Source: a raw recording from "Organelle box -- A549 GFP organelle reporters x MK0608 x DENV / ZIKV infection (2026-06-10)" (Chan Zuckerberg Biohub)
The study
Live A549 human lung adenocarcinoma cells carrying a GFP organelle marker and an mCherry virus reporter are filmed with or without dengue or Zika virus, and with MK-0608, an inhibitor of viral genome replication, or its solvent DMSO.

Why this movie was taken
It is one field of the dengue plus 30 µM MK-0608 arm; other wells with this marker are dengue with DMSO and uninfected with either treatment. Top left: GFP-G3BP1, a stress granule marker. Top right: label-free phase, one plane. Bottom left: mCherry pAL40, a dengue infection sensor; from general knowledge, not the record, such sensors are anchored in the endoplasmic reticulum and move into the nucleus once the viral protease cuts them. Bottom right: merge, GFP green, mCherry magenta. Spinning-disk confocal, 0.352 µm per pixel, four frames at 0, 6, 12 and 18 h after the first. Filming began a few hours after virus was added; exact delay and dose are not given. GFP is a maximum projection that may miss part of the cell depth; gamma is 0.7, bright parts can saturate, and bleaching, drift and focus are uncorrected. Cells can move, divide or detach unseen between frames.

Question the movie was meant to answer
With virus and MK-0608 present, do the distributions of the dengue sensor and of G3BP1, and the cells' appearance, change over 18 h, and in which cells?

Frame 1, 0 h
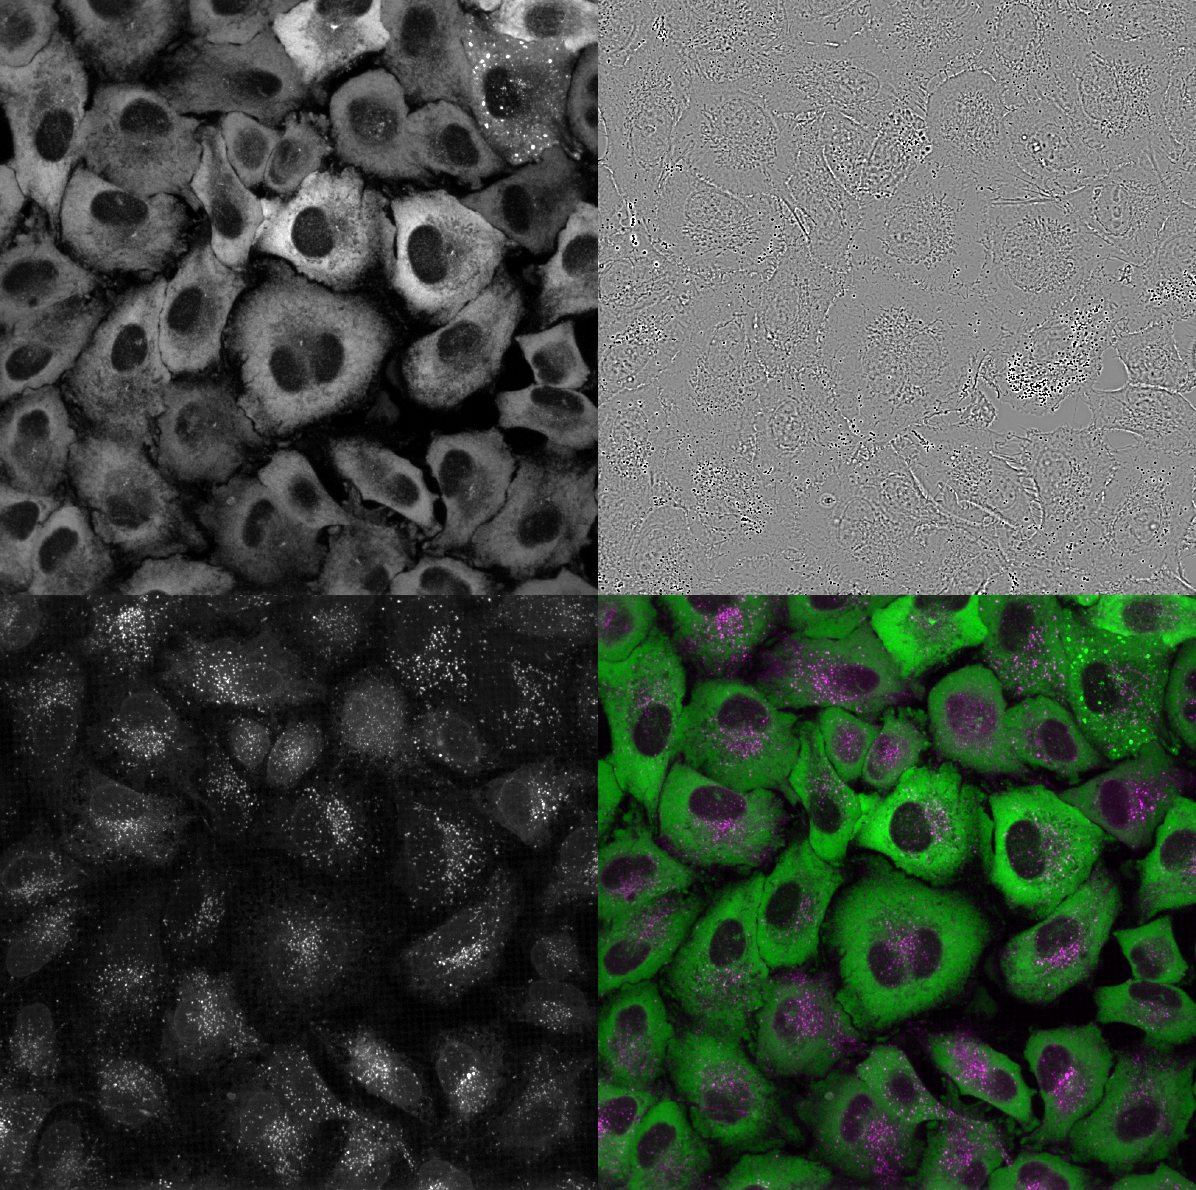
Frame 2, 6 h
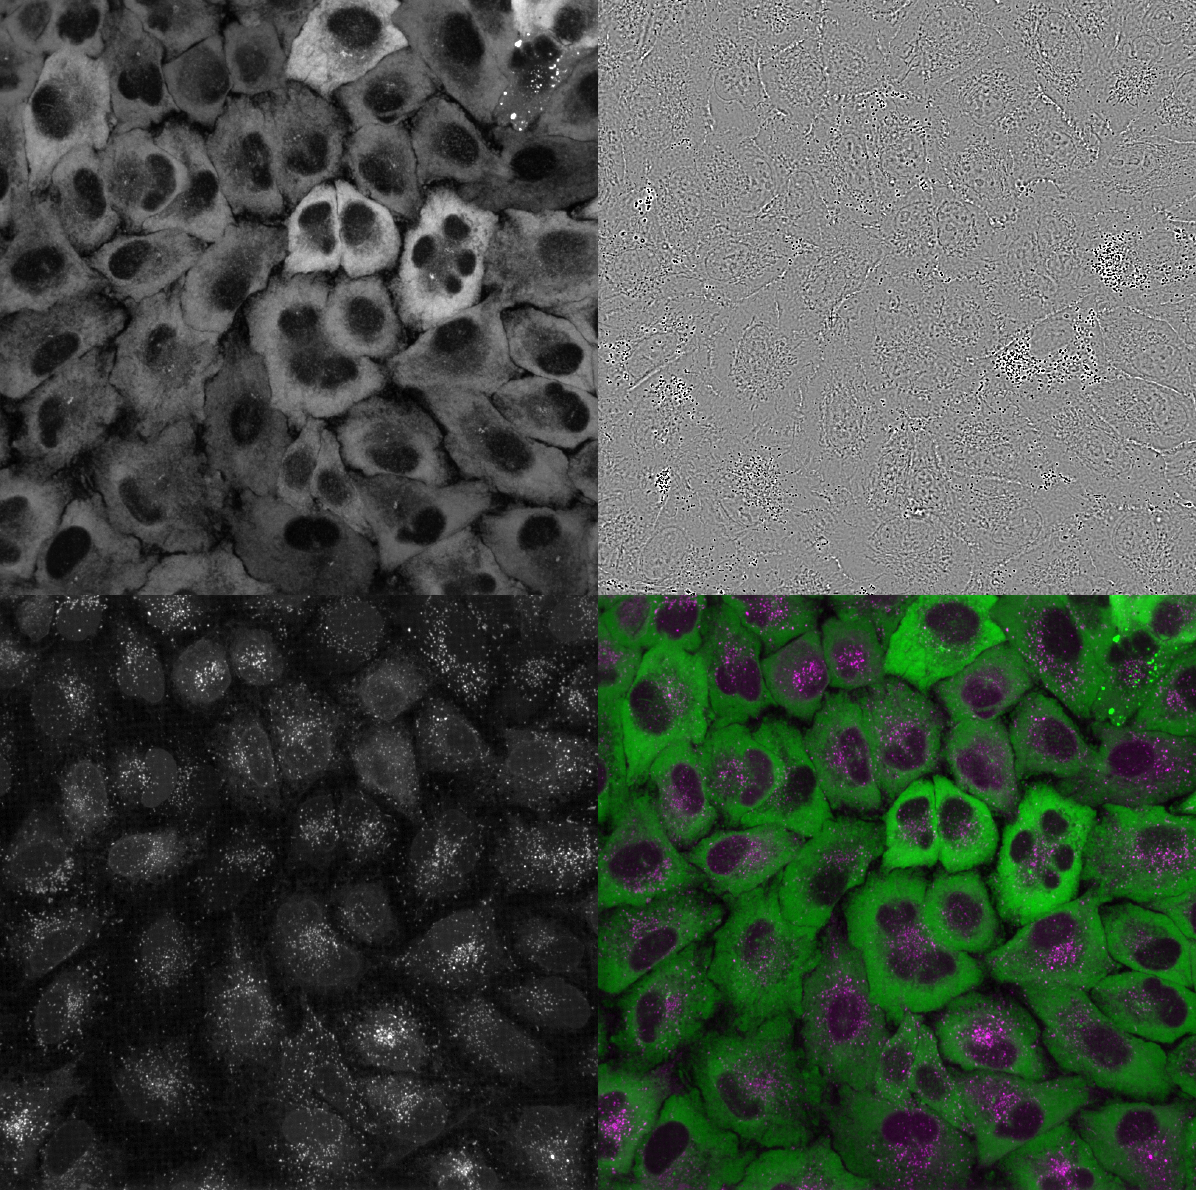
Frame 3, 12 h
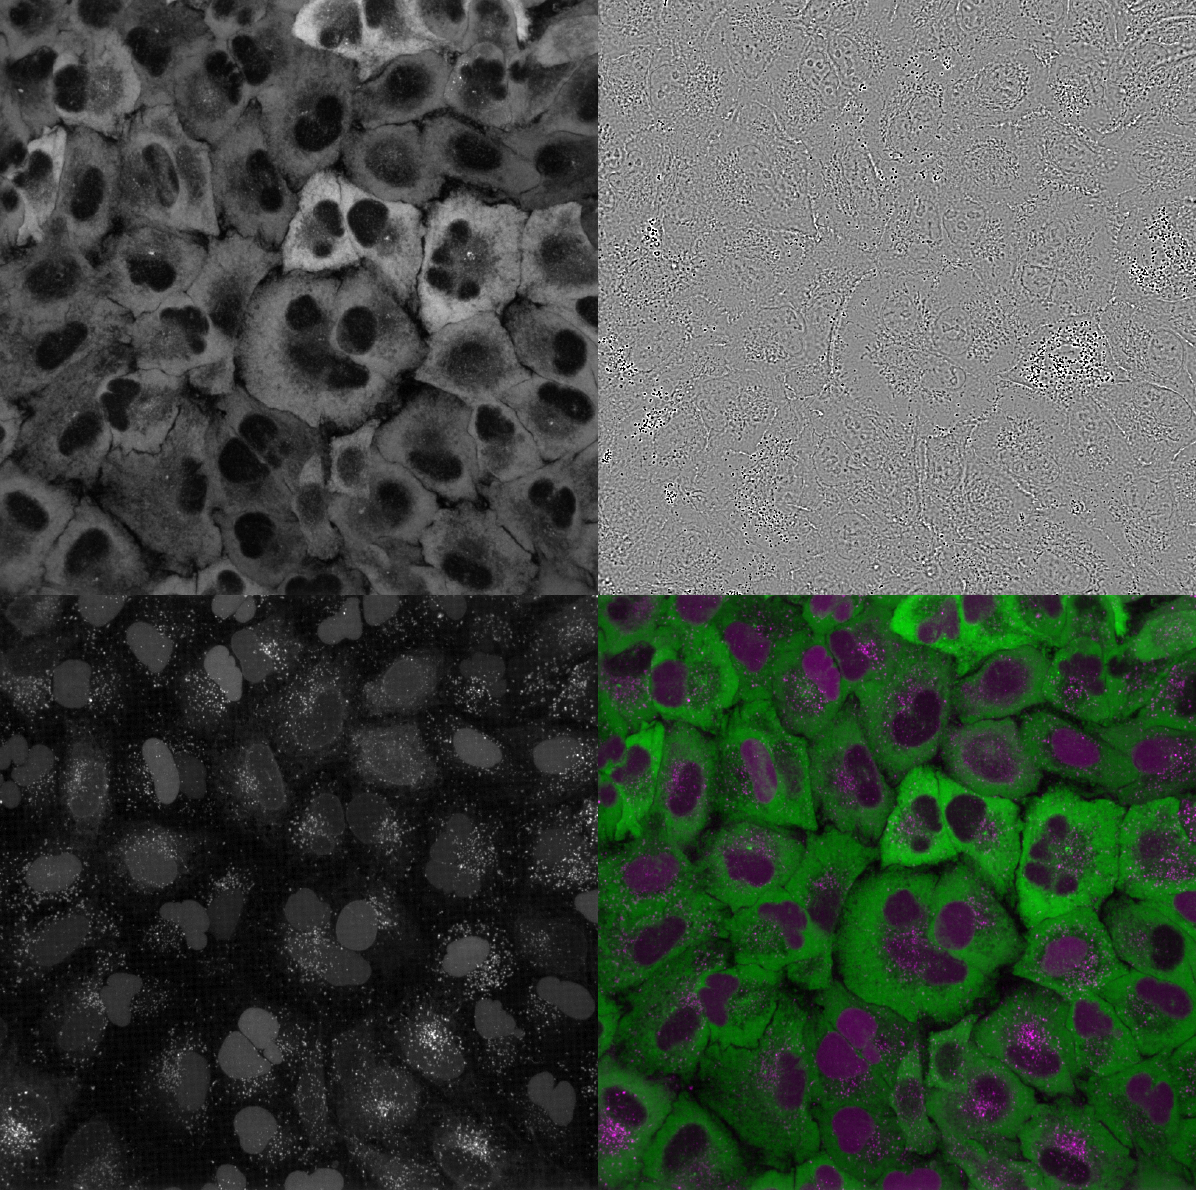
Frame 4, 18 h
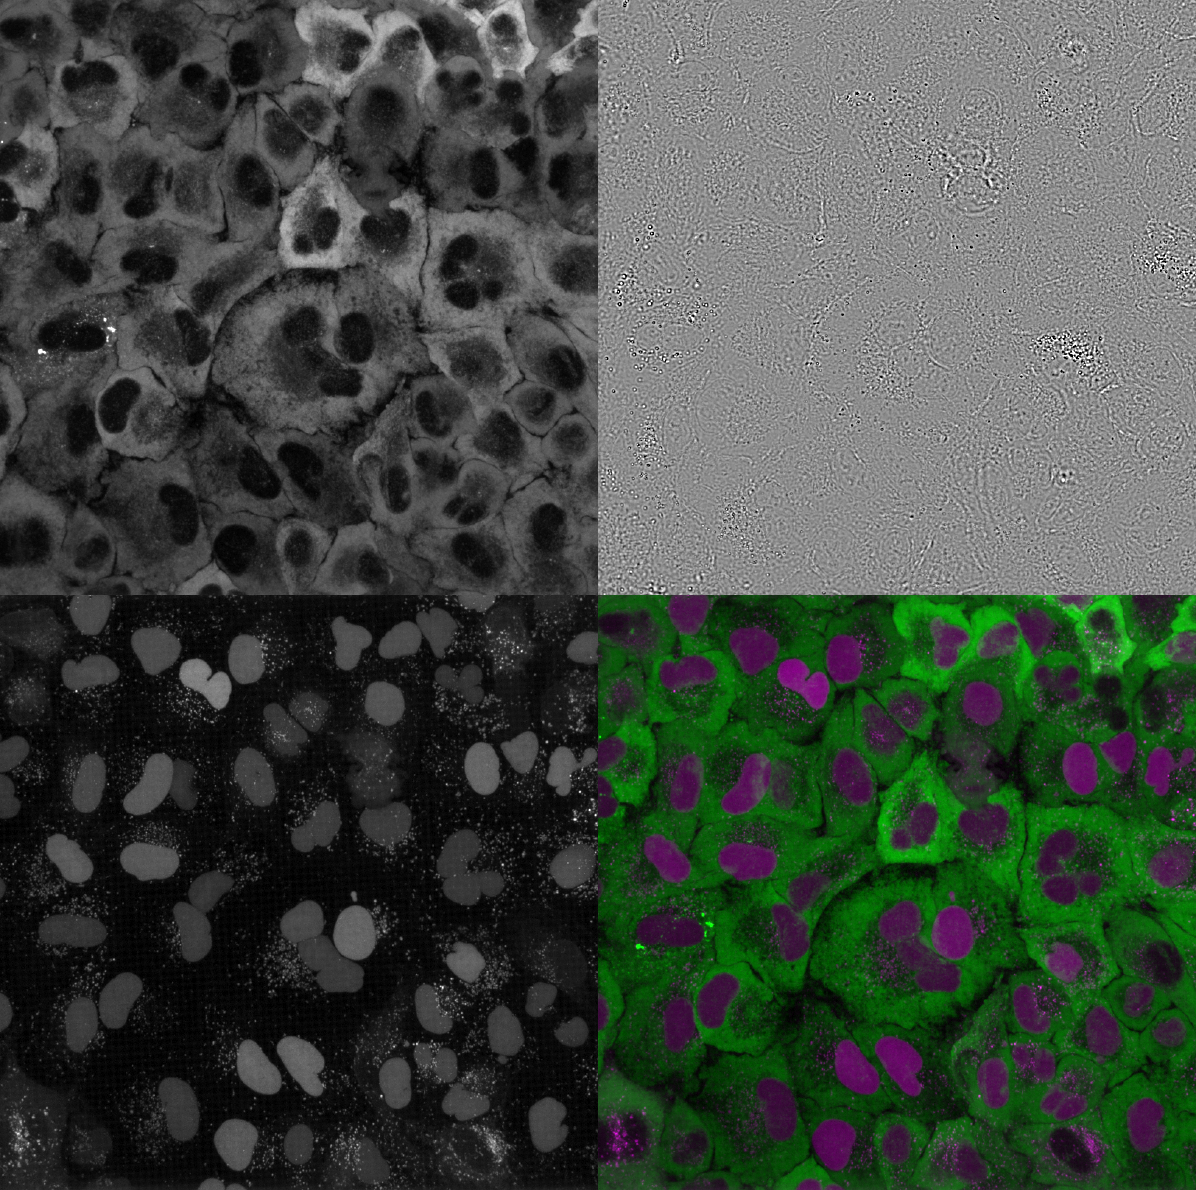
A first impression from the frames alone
Dengue sensor is cut in most cells despite 30 µM MK-0608, after a lag. Nuclear mCherry is near baseline at 6 h, fills about half the nuclei at 12 h and about four in five at 18 h, while the ER haze drains from filled cells. Uninfected wells stay low, so the move needs virus and viral protease is the simplest cause. It lags the DMSO dengue well by roughly 6 h. The drug should block genome copying. Inference: either slow translation of incoming genomes eventually makes enough protease, or replication escapes partial inhibition. If the first holds, the sensor reports entry and translation rather than replication, which would limit its use in antiviral screens.

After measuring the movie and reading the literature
Dengue sensor still fires, delayed, under polymerase drug
In one well of lung cells given dengue virus and a drug meant to stop the virus copying its genome, a sensor for the virus's protein-cutting enzyme still filled 89 of 102 scored nuclei by 18 hours, about six hours later than in one well without the drug; why it fills is untested.

The tests that would settle the cause (protease inhibitor, polymerase-dead genome, viral RNA in the same cells, repeat wells) cannot be run on these movies. What follows separates what is seen from what is inferred.

Dengue makes a protease, NS2B-NS3, early in infection. The mCherry sensor is, from general knowledge, held at the endoplasmic reticulum until that protease frees it to enter the nucleus. MK-0608 is aimed at a later step, copying of the genome.

The sensor does move. Nuclei were outlined from the G3BP1 channel, independently of the sensor. In the main field filled nuclei go from 3/46 at 6 h to 19/41 at 12 h and 41/46 at 18 h, while haze drains from filled cells. Pooled with a second field of the same well: 4/79, 37/83, 89/102. Two dengue-DMSO fields give 38/68, 68/72, 78/78, so filling in the drug well comes about 6-7 h later, and its filled nuclei are dimmer. One uninfected field with drug and one with DMSO stay at 0-9%. A looser segmentation lowers the drug fields to 71-76% at 18 h, with uninfected at 2-5%. A softer cut-off lifts uninfected fields to as much as 26%, so exact percentages depend on method. Projection, drift and clipping do not explain the contrast.

The first reader's description is right. Its explanation was left open between translation of incoming genomes and escape from partial inhibition, and remains so. I favour incomplete or late inhibition (about 0.55): published EC50s for the same compound in other flaviviruses are 5-15 µM and one study used 178 µM, and cleavage accumulates. Incoming-genome translation (about 0.25) and a simple dose difference between single wells (about 0.13) are not excluded.

G3BP1 gives only a hint. At 18 h, DMSO fields have many granule-bearing cells and the drug fields few. At a comparable sensor stage, one count shows more granules with DMSO, the other shows no difference. It cannot decide whether sensor filling is uncoupled from replication.

The warning about screening needs narrowing. The nearest known work, a dengue NS3-cleavage sensor (PMC5697845), already fell dose-dependently with 2'-C-methyladenosine and agreed with virus yield at 24 h. Such sensors do respond to this drug class. What is left as new is timing: in this one comparison, 6 h separates the wells (4/79 against 38/68) far better than 18 h (89/102 against 78/78). That is a practical point, and needs repeat wells. No paper accompanies the record.

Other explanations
1. Translation of incoming genomes alone makes enough protease (about 0.25). For: polymerase inhibition need not block first-round translation; cleavage is catalytic; granules are few at 18 h; nuclei are somewhat dimmer at matched stage. Against: it needs a near-complete block at a modest multiple of published EC50s and virus entry into nearly all cells; dose is unknown. Not excluded.
2. The delay is a well-to-well difference in virus dose or timing, with the drug doing little (about 0.13, including drug not delivered or inactive). For: one well per arm. Against: fewer granules and later filling agree with an active drug, but a lower dose would give both. Not excluded.
3. Protease carried in the inoculum (about 0.02). Against: nuclei are at baseline at 0 and 6 h (7/138 filled in pooled drug fields).
4. Leak, stress or drug effect without virus (about 0.02). Against: uninfected + drug 2/127 filled over 6-18 h, one field.
5. Host protease or nuclear-pore change induced by infection rather than NS2B-NS3 (about 0.02). Not tested here.
6. Projection, drift, focus, bleaching or scaling artefact (<0.01): see observation checks.

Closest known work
Nearest: PMC5697845 (opened), DENPADS, an NS3-cleavage sensor releasing Cre, BHK-21 cells, m.o.i. 5, 2.5-20 µM 2'-C-methyladenosine (close relative of MK-0608) added after 3 h. Same: dengue protease sensor with a 2'-C-methyl adenosine inhibitor; signal falls with dose, agreeing with virus yield. Differs: one 24 h absorbance endpoint, no single-cell time course; residual values per dose could not be read from the text.
PMC9640912 (opened): FlavER, ER-anchored NLS reporter; dead protease gives no translocation; nuclear signal from about 8 h after infection, MOI 10. No replication inhibitor in the passages read.
PMC4862633 (opened): 7DMA (same compound) against Zika; EC50s; acts at onset of RNA synthesis. No sensor.
PMC7229856 (opened): NS5 represses viral genome translation. Background.
PMC10653888 (opened): PKR response in dengue/Zika; no granule or drug passage found beyond references.
PMC6613768 (not opened, abstract only): Zika disrupts arsenite-induced stress granules, so granules late in dengue here are not simply predicted by it.
Pahmeier et al. 2021, cited by PMC9640912, was not found and not checked.
Left as new: the timing of sensor filling in single frames of cells given MK-0608, i.e. a delay with nearly complete filling later; not found in print within a limited search.

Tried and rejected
- First segmentation took gaps as nuclei and underestimated filling; replaced in a check by rules on solidity and minimum mCherry. Both are reported because the second can overestimate.
- Distribution shape as a test of slow translation versus late replication: MK 12 h and DMSO 6 h are both broad and overlap; no discrimination.
- G3BP1 granules as a second readout: the local-contrast count was noisy. Its clusters at 18 h were 0 and 6 (MK), 14 and 18 (DMSO), 1 and 2 (uninfected). A second count gave grouped granules at 18 h of 16 and 38 (MK), 330 and 207 (DMSO), 6 and 0 (uninfected). Both agree at 18 h. At 12 h DMSO clusters in a check (4 and 6) were no higher than drug fields at 12 or 18 h (4, 4, 0, 6), against a stage-matched difference; a check gave 53 and 132. Uninfected fields reached 60 at 0 h in a check, and the main field had a granule cell at 0 h.
- One search was refused as the allowance was used; dengue-specific EC50 in A549 not found.

